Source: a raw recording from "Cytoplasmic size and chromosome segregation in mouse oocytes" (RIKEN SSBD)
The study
The authors artificially halve or double the cytoplasm of mouse oocytes, film controls alongside, and test whether cytoplasmic size affects the acentrosomal spindle and chromosome segregation in meiosis I.

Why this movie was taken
It is one of many recordings made to compare meiosis I in oocytes of different cytoplasmic size. Whether this oocyte is halved, doubled or a control was not recorded, nor was its stage at the first frame. Left panel: confocal fluorescence, a maximum projection of 11 planes 4 µm apart. The archive names no markers; green (EGFP channel) is probably spindle microtubules and magenta (mCherry channel) probably chromosomes, both inferred. Right panel: transmitted light, middle plane only. 160 frames, about 5.17 min apart, 0 to 821.8 min; 0.119 µm per pixel, field 53 µm, so the whole oocyte may not be in view. 38 frames are missing and black. Jumps of the whole field are probably the microscope re-centring. Images are smoothed, gamma 0.8, with fixed contrast per channel set for this movie alone; bleaching is uncorrected, and a weak channel can show mostly background. The recording was not chosen for what it shows and may be uneventful.

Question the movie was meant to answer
How do the green and magenta signals change in shape, arrangement and position during meiosis I in this oocyte, and when?

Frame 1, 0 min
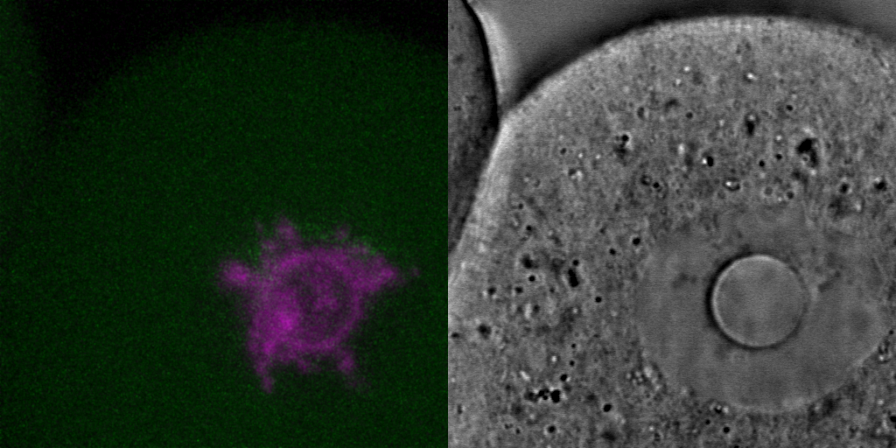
This is a mouse oocyte still in prophase I arrest, or only just released from it. Transmitted light shows an intact germinal vesicle about 27 µm across, its clear nucleoplasm excluding the granular cytoplasm and holding one large, round nucleolus. The chromatin, probably what the mCherry channel marks, rings that nucleolus and sends clumps outward. This resembles the "surrounded nucleolus" arrangement, which in other work is typical of fully grown, transcriptionally quiet oocytes competent to resume meiosis (PMC10380668). The EGFP probe, probably a microtubule marker, is spread dimly through the cytoplasm and is weaker over the nucleus. It forms a faint arc along the nuclear border, probably at perinuclear organizing centres, but no spindle, as expected before nuclear breakdown.

From other studies, rising CDK1 activity dissolves the envelope and condenses the bivalents. Lacking centrioles, the oocyte then builds its spindle from many microtubule-organizing centres and chromosome-driven nucleation. The microtubules gather into a ball, become bipolar and align the bivalents. Actin moves the spindle to the cortex, where homologues separate and a small polar body is extruded.

The experiment asks whether cytoplasmic volume, which sets the supply of spindle components and may dilute nuclear factors and checkpoint signals, alters this sequence. This cell's size class is unknown, and only part of it is in view.

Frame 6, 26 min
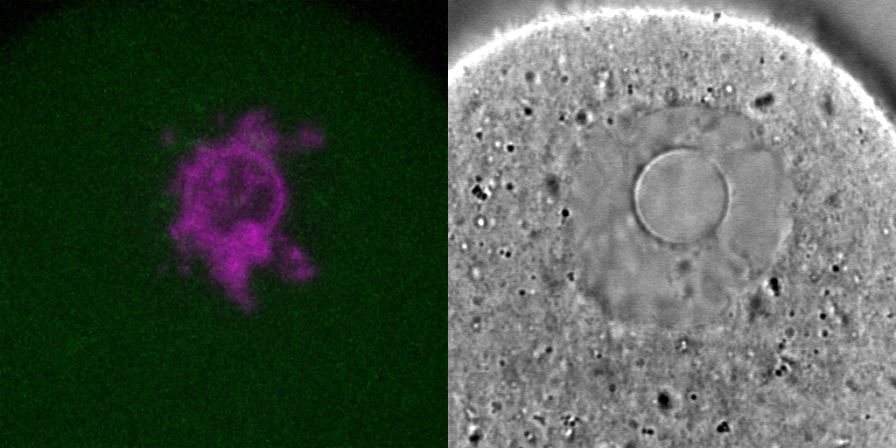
The oocyte's germinal vesicle is changing shape but has not broken down, so the cell has probably left prophase arrest. Its boundary, smooth and round through 10 min, is irregular at 21 min and lobed and indented by 26 min. In other oocytes, CDK1 phosphorylates lamins and pores while cytoskeletal forces wrinkle the weakening envelope. Some of the lobing could reflect a shifted focal plane. The nuclear barrier still holds: the clear nucleoplasm keeps out granules, and the EGFP probe stays weaker over the nucleus than in the cytoplasm, at least as clearly as at the start. Smaller molecules could still leak through the pores.

The nucleolus remains sharp and round, about 11 µm across. The chromatin still rims it, but more now sits in a dense mass on one side, with separate clumps further out. This fits early condensation, though rotation of the nucleus could also rearrange it.

The faint EGFP patches along the nuclear border are clearest at 10 min and less distinct by 26 min. They may be microtubule-organizing centres, which in other mouse oocytes dynein stretches into ribbons on the envelope before breakdown (PMC4501430). No spindle has begun to form.

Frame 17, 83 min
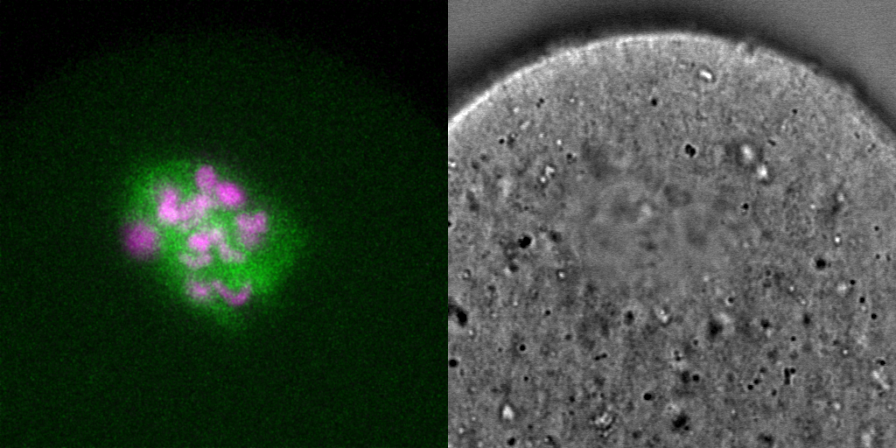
The oocyte has completed nuclear breakdown and is building an early, not yet bipolar spindle. Breakdown falls between 36 and 41 min. At 36 min the nucleolus is sharp and the nucleus still excludes the EGFP probe. By 41 min the nucleolus is gone, the probe has entered, and only a ragged patch of clear nucleoplasm remains; granular cytoplasm has filled it by 52 min.

The chromatin loses its perinucleolar ring in the same step, collapses by 41 min into a dense mass with trailing threads, and tightens to about 13 µm by 62 min. Condensation, with loss of nucleolar and envelope anchorage, probably drives this.

Just before breakdown, at 36 min, EGFP foci stand all around the nucleus, probably organizing centres spread along the envelope, as dynein is known to do (PMC4501430). Strong accumulation starts only at 57–62 min. Breakdown lets tubulin reach the chromosomes, where RanGTP is known to promote nucleation. By 83 min the probable microtubules form a mass about 20 µm across, and the chromosomes have spread into short, separate bodies, probably bivalents, some near its surface. No poles or metaphase plate are clear.

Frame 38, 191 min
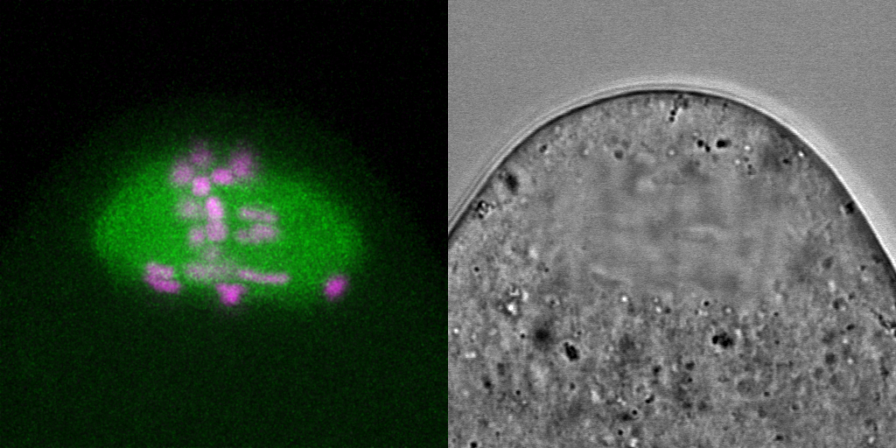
The oocyte has turned its microtubule mass into a bipolar spindle and is now in prometaphase I, with the bivalents still congressing. Elongation is fast at first: the probable microtubules stretch from about 21 µm to about 28 µm by 103 min, then more slowly to 31–32 µm by 140 min, where they hold. In other oocytes, kinesin-5 slides antiparallel microtubules to drive this (PMC12457643). The granule-free zone in transmitted light supports a real spindle, blunt-ended and about 17 µm wide.

Chromosome alignment lags. At 103 min the bivalents lie largely around the spindle's periphery, resembling the "prometaphase belt" described elsewhere (PMC12457643). They then spread over some 21 µm of the axis, though most have drawn in toward the equator by 176–191 min. Several are stretched along the spindle axis, probably pulled toward both poles by kinetochore attachments. One, near a pole since about 134 min, has not joined them.

The spindle turns roughly parallel to the nearest cortex by 124 min and creeps toward it sideways, the gap shrinking from about 10 to 7 µm by 191 min. This is probably slow migration, although the cell outline also changes. There is no anaphase.

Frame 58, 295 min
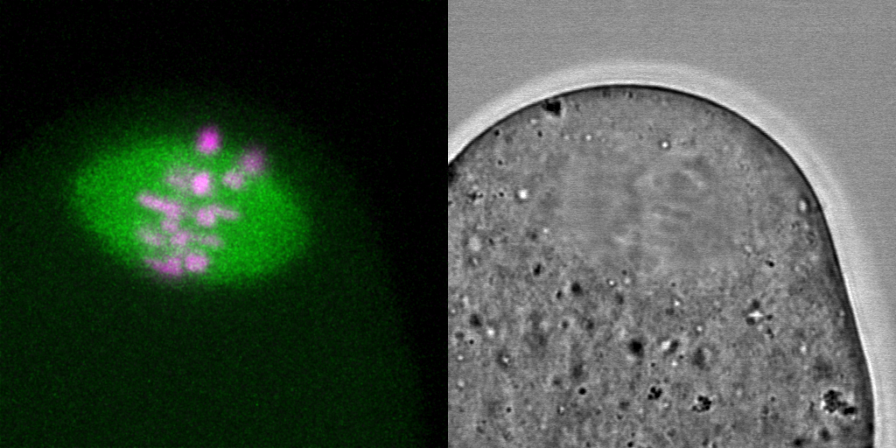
The oocyte remains in prometaphase I: it draws its bivalents to the spindle equator early in this interval, but the arrangement opens again. The straggler near one pole at 191 min is no longer there by 212 min. The chromosomes narrow from about 21 µm along the axis to a band about 9 µm deep at 217–222 min, with a few bivalents at or beyond the spindle margin. They then spread to about 17 µm by 269–274 min, several displaced toward one pole, before closing to about 12 µm at 295 min. The spindle looks slightly shorter when the spread is widest, so tilt probably adds to it.

Several bivalents stay elongated along the axis, which suggests tension. Mouse oocytes elsewhere repeatedly make and correct kinetochore attachments for hours while the checkpoint restrains APC/C, which probably explains this slow alignment.

The spindle stays bipolar and blunt-ended, but its apparent length falls from about 31 to 28 µm, mostly by 222 min. Its axis swings about 20° and partly returns. Its centre continues toward the cortex, from about 18 to 15 µm away, consistent with slow migration. Homologues have not separated.

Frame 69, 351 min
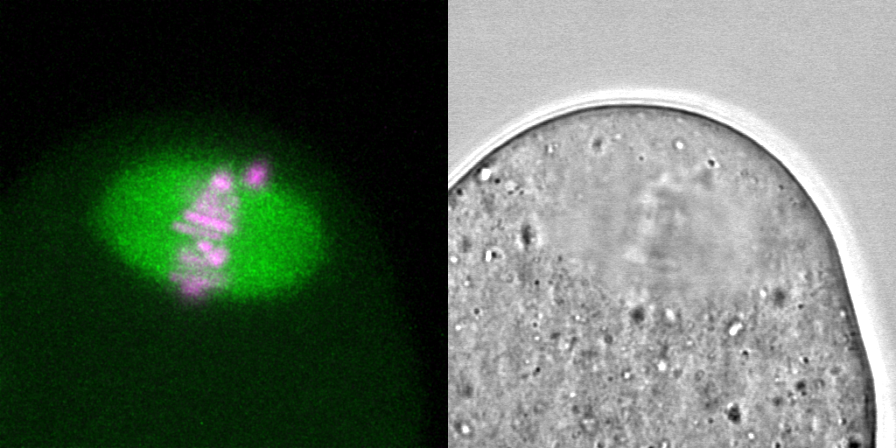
The oocyte is approaching metaphase I: most bivalents have now gathered into a plate at the spindle equator, though alignment is incomplete. At 315 min many bivalents form a loose ring spread over about 11 µm of the spindle axis, little different from 295 min and perhaps partly a plate seen obliquely. The main gathering comes late, between 331 and 351 min. The plate is now about 7–8 µm deep. Several bivalents lie side by side, elongated along the axis, as expected if homologous kinetochores are pulled toward opposite poles while chiasmata hold them together.

One body remains off the plate by about 4 µm, at the cortex-facing spindle margin; two lay there at 315 and 331 min, so one has probably joined. The other may lack stable bi-orientation. Elsewhere, strengthening kinetochore fibres support such late alignment, but a change in spindle tilt could make the plate look narrower.

The spindle stays about 26–28 µm long and about 6 µm beneath the cortex, and no anaphase has begun.

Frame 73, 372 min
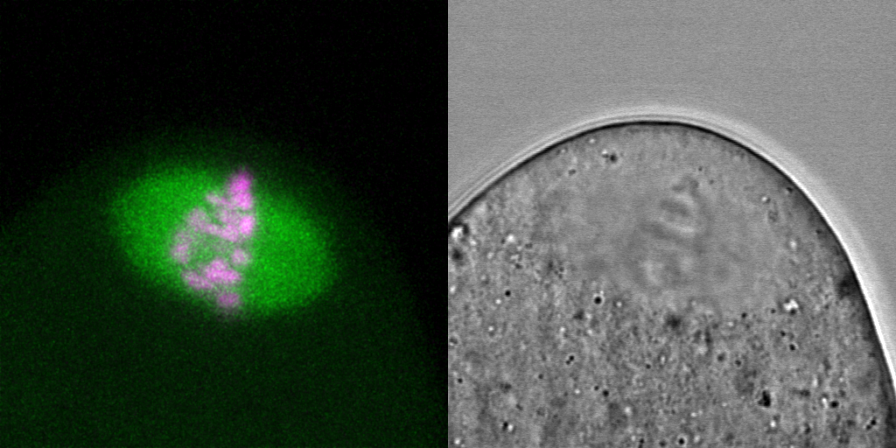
The oocyte is close to metaphase I, and its last obvious straggler has now joined the edge of the equatorial plate. The displaced body at the cortex-facing margin lies against the plate by 357 min and in line with its edge by 367–372 min. This steady approach suggests that its kinetochores have gained attachments to both poles, though it stays at the spindle surface, where microtubules are sparser.

The plate is at its tightest, about 7 µm deep, from 357 to 367 min, with bivalents still elongated along the axis. By 372 min it appears as a ring about 9 µm deep with a chromosome-poor centre. In the single transmitted-light plane the chromosomes still form a band only about 6 µm deep, so the plate has probably tilted with the spindle and its ring of bivalents is seen obliquely; some real loosening of alignment is also possible.

Two separating chromosome sets are not evident, and the spindle is no closer to the cortex.

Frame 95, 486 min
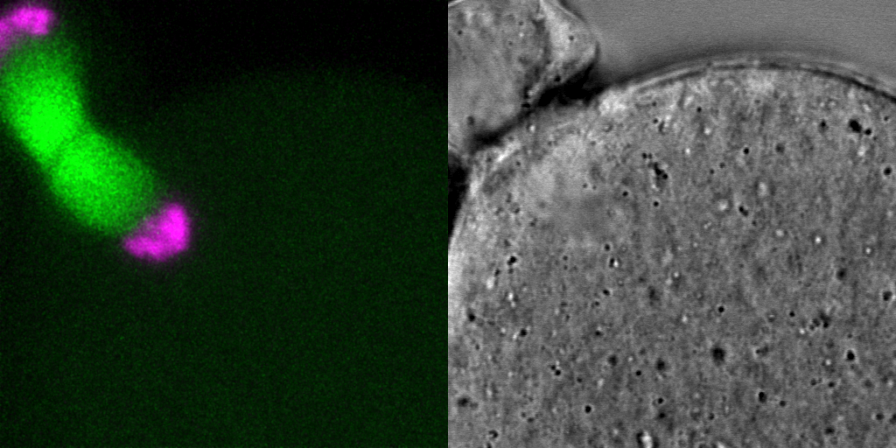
The oocyte has gone through anaphase I and is extruding its first polar body. Between 382 and 450 min the bivalents project as a belt about 10–12 µm deep, but in the single transmitted-light plane they mostly form a band about 5 µm deep lying off-centre within it. That is how a tilted plate would look, so the oocyte probably held metaphase I, although some looseness cannot be excluded. One bivalent sits at the plate's cortex-facing rim, beyond the brightest microtubules, until at least 444 min.

By 465 min smaller, dimmer, more numerous bodies lie in two groups about 8–9 µm apart, also separate in the middle plane: homologues have probably parted since 450 min. APC/C activation is known to let separase cleave arm cohesin. The spindle is then about 26 µm long, near-parallel to the cortex and 4–5 µm beneath it, having crept nearer since 372 min.

Within the next 21 min the spindle swings across the cortex and the chromosome sets, now compact, move about 30 µm apart, one in the protrusion. Elsewhere, falling CDK1 activity triggers actin-driven spindle movement that raises this protrusion (PMC6168559). The probable microtubules brighten into two bundles split by a narrow dark midzone near the furrow, as in a central spindle. Their continuity suggests abscission is unfinished.

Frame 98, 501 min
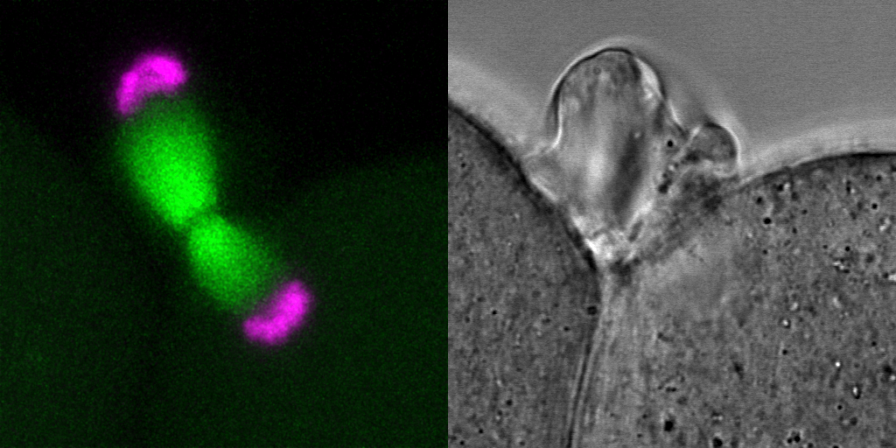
The oocyte is in late anaphase or telophase I, and its cleavage furrow is closing around the central spindle. The chromosome sets move only from about 30 to 32 µm apart, so most separation was over by 486 min. Meanwhile the spindle's waist narrows from roughly 7 to 4 µm, mostly by 491 min, and keeps its thin dark midzone. The furrow, probably an actomyosin ring as in other oocytes, would be bundling antiparallel microtubules there. The halves remain connected, so abscission is not evident.

The oocyte-side half thins and dims more than the polar-body half, perhaps through uneven disassembly, though tilt could contribute. Both chromosome sets stay compact and cupped around the spindle ends, with no obvious laggards.

The forming polar body changes from a broad, irregular protrusion to a narrower dome with a smaller bleb beside it, suggesting cortical contraction, although a shifted focal plane could exaggerate this. It sits in a cleft beside another granular body, probably a neighbouring oocyte, though a lobe of this one is possible.

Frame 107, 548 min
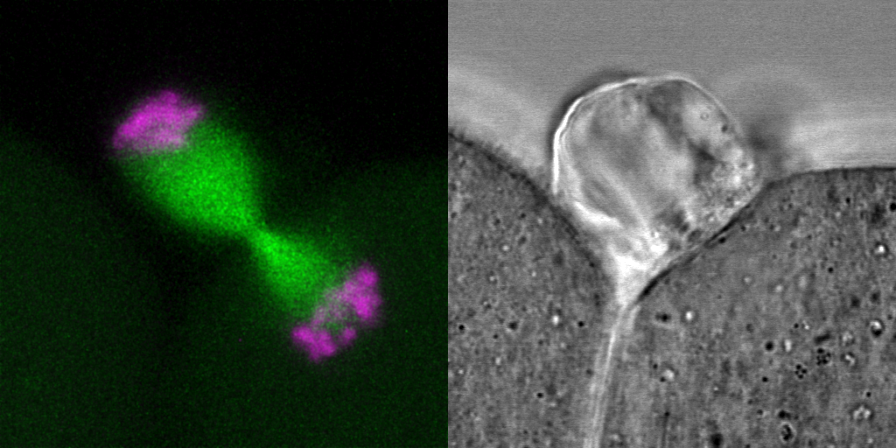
The oocyte is completing telophase I and probably starting its transition to meiosis II. The chromosome sets stay about 31–32 µm apart, so segregation has ended, while the central spindle is squeezed from about 4 to 2.5 µm across, mostly after 522 min. Its dark midzone persists through 522 min at about two-thirds of the flanking brightness, then is less distinct at 543 min and cannot be told apart from the thinning neck at 548 min, perhaps because antiparallel microtubules are being compacted into a midbody. The bridge still looks continuous, so abscission remains unproven.

The chromosomes stay compact through 522 min, but by 543–548 min the oocyte-side set has spread from about 8 to 11–12 µm and resolved into separate bodies, probably dyads. The microtubule probe now reaches among them. Elsewhere, CDK1 rises again without an interphase and microtubules reassemble around the chromosomes, which fits, although no second bipolar spindle is visible. The polar-body set loosens and dims too; bleaching may contribute.

The polar body rounds toward a single dome, but a granular lobe still flanks it, so its cortical contractility has relaxed only partly, if at all.

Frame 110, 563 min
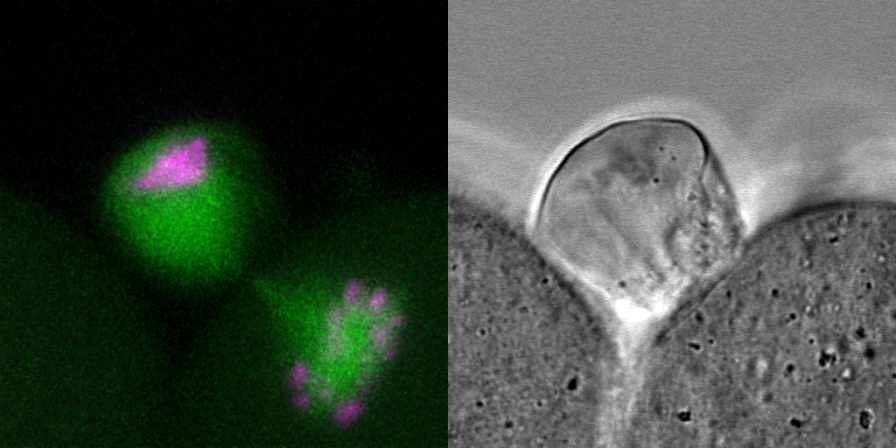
The oocyte is dismantling its anaphase spindle and probably beginning to build the meiosis II spindle around its retained chromosomes. The oocyte-side set opens from about 12 to 15 µm, mostly after 553 min, into separate bodies, probably dyads, ringing a new mass of microtubules. This resembles the belt seen in prometaphase I and fits chromosome-driven nucleation as CDK1 recovers, though no poles are clear yet. A fading taper toward the neck is the old half-spindle's remnant.

The polar body takes another course: its half-spindle rounds into a diffuse signal filling much of the body, probably as microtubules disassemble and free tubulin spreads, while its chromosomes stay together in a compact wedge.

The bridge thins by 553 min and shows a narrow gap by 563 min. Its microtubules have probably lost continuity there, but a midbody could exclude the probe, and membrane scission is not resolved.

A granular lobe still flanks the polar body.

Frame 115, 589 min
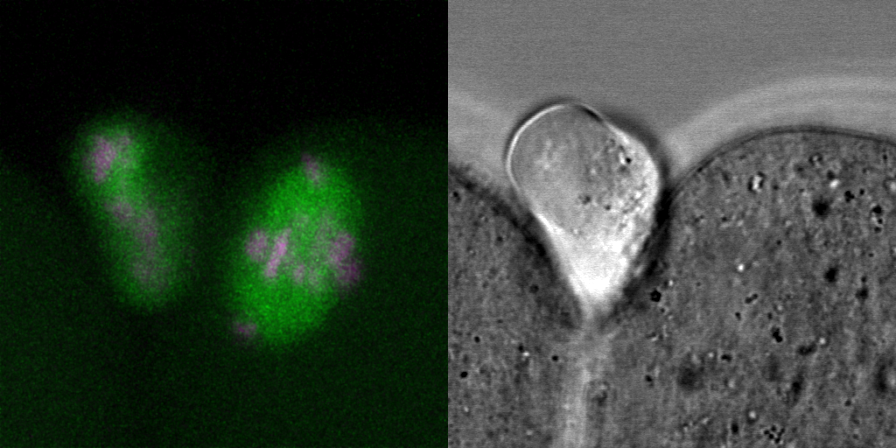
The oocyte has built a bipolar meiosis II spindle and is congressing its dyads, so it is now in prometaphase II. By 574 min the probable microtubules have lengthened to about 23 µm, and the taper toward the neck is gone. They then change little in length but broaden from about 11 to 13 µm, though tilt could contribute. The dyads are still scattered over about 17 µm of the spindle at 574–579 min, and by 589 min most form a loose equatorial band about 10 µm deep. One dyad remains near each pole. Another is stretched along the axis, suggesting its sister kinetochores are pulled toward opposite poles.

The polar-body chromosomes follow a different course: still a compact wedge at 574 min, they loosen and dim abruptly by 579 min and become a faint strand about 15 µm long within an elongated EGFP signal by 589 min. Decondensation or an abortive spindle could explain this, but the body itself also narrows within the cleft.

No bridge signal is visible from 574 min, consistent with severed microtubules; membrane abscission remains unproven.

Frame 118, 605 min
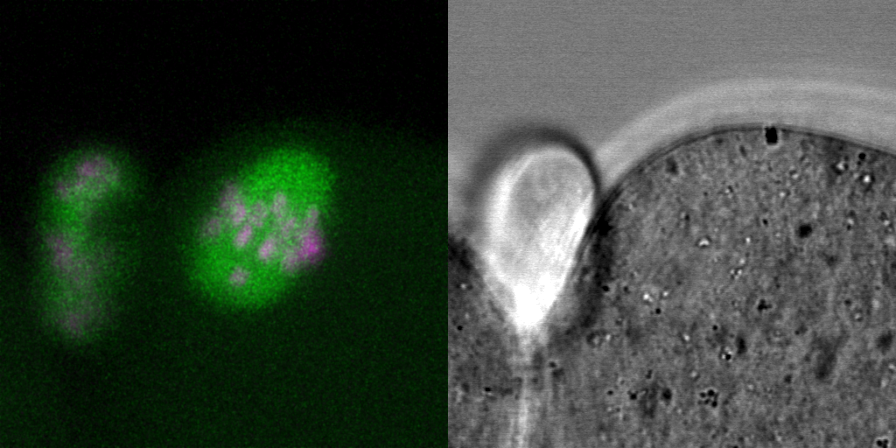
The oocyte is bringing its last pole-associated dyads into the equatorial group, so prometaphase II is advancing toward metaphase II. The dyad beside one pole at 589 min is no longer there by 594 min, and the other has moved inward by then; none remains at either pole by 600 min. At 605 min most dyads occupy a band about 8–9 µm deep, with one a few micrometres off it. This probably reflects sister kinetochores gaining attachments to both poles, though no tight plate has formed. A brighter clump persists at the spindle margin away from the polar body, perhaps several overlapping dyads.

The spindle stays about 22 µm long and its axis turns by roughly 15°. The polar-body signal turns the same way, by about 25°, which favours rolling of the oocyte over active spindle rotation.

The polar body's chromosomes remain faint, scattered clumps without clear bipolar order, so an organised second spindle there looks unlikely. Its narrower outline could largely be that same roll.

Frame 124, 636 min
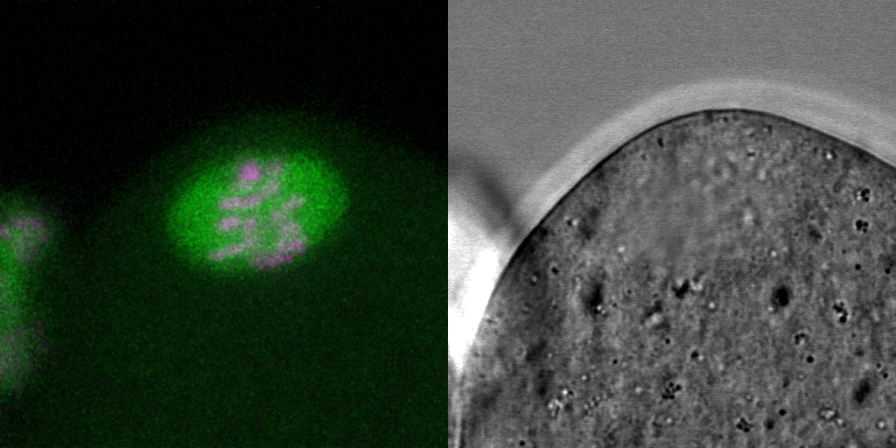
The oocyte is holding a bipolar meiosis II spindle of about 21 µm while its dyads form a loose equatorial belt, so it is in late prometaphase II rather than settled metaphase II. Many dyads are now drawn out along the spindle axis, suggesting that sister kinetochores pull toward opposite poles. The belt is not tightening: it is about 11 µm deep at 636 min, in two rough columns. This is more likely an oblique view of a ring than anaphase II, since no two sets are moving apart. The marginal clump loosens by 636 min, perhaps as overlapping dyads separate in view.

The spindle turns about 35°, mostly by 625 min, ending nearly parallel to the cortex above it and farther from the polar body. Its granule-poor zone enters the middle plane by 615 min. The polar-body signal barely turns this time, so a shared roll cannot explain everything; the oocyte probably rolls relative to its polar body, perhaps with some active spindle rotation. The polar body is leaving view, so its chromosomes' fate is unresolved.

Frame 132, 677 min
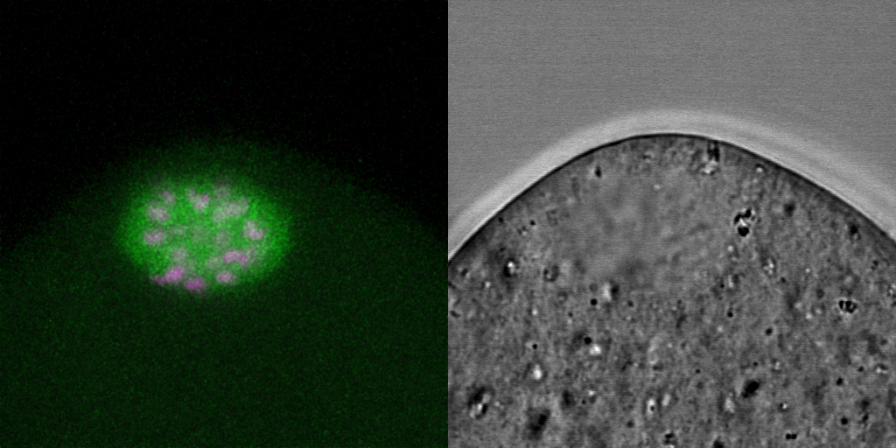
The oocyte keeps its meiosis II spindle, and its dyads spread from a belt into a broad oval, probably as the spindle axis tips toward the viewer. Between 641 and 677 min the dyads, at first drawn out along the spindle axis, come to look mostly short and round. By 677 min more than a dozen of the expected 20 form a rough ring about 13 µm by 11 µm, with fainter bodies inside it. The oval widens most in the last 5 min, and the spindle's apparent length falls only from about 21 to 20 µm, so the tip is probably modest and some loss of alignment cannot be excluded.

The spindle stays about 5 µm beneath the cortex, and the polar body is all but out of view by 656 min, probably through oocyte rolling plus re-centring.

No sister separation is evident. Elsewhere, Emi2 restrains APC/C at this stage (PMC4602232), but the tilt prevents confirming settled metaphase II.

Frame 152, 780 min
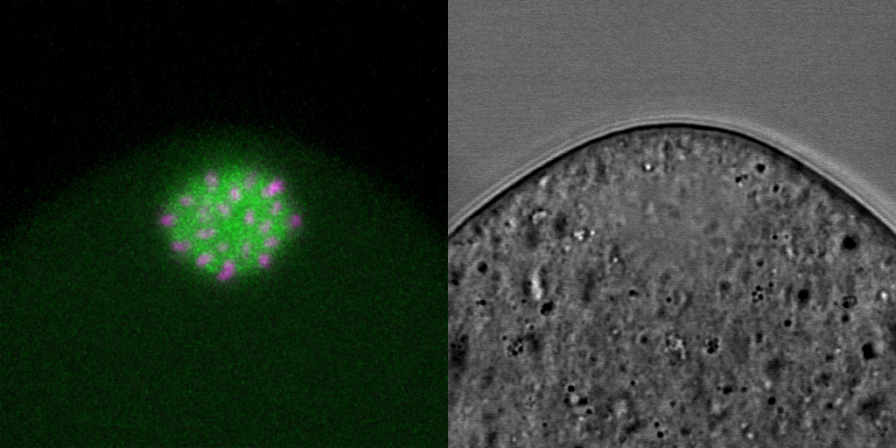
The oocyte keeps its meiosis II spindle, which now appears to be seen almost end-on, so it is probably in or near metaphase II. The turn is not steady: the spindle is still about 21 µm long at 713 min, with many dyads drawn out along its axis in a partly side-on view. From 729 min its outline shortens, with a brief lengthening near 760 min, and by 780 min it is nearly round, about 15 by 13 µm. Roughly 20 separate bodies are now countable, close to the 20 dyads expected.

They occupy the interior as well as the rim, so the dyads fill a disc rather than an empty ring. Several sit at or just outside the microtubule margin. A plate seen face-on fits best, but a spindle collapsing into a ball could look similar in this projection.

The spindle stays 4–5 µm beneath the cortex. No sister separation is evident, consistent with metaphase II arrest, although this view could hide movement along the axis.

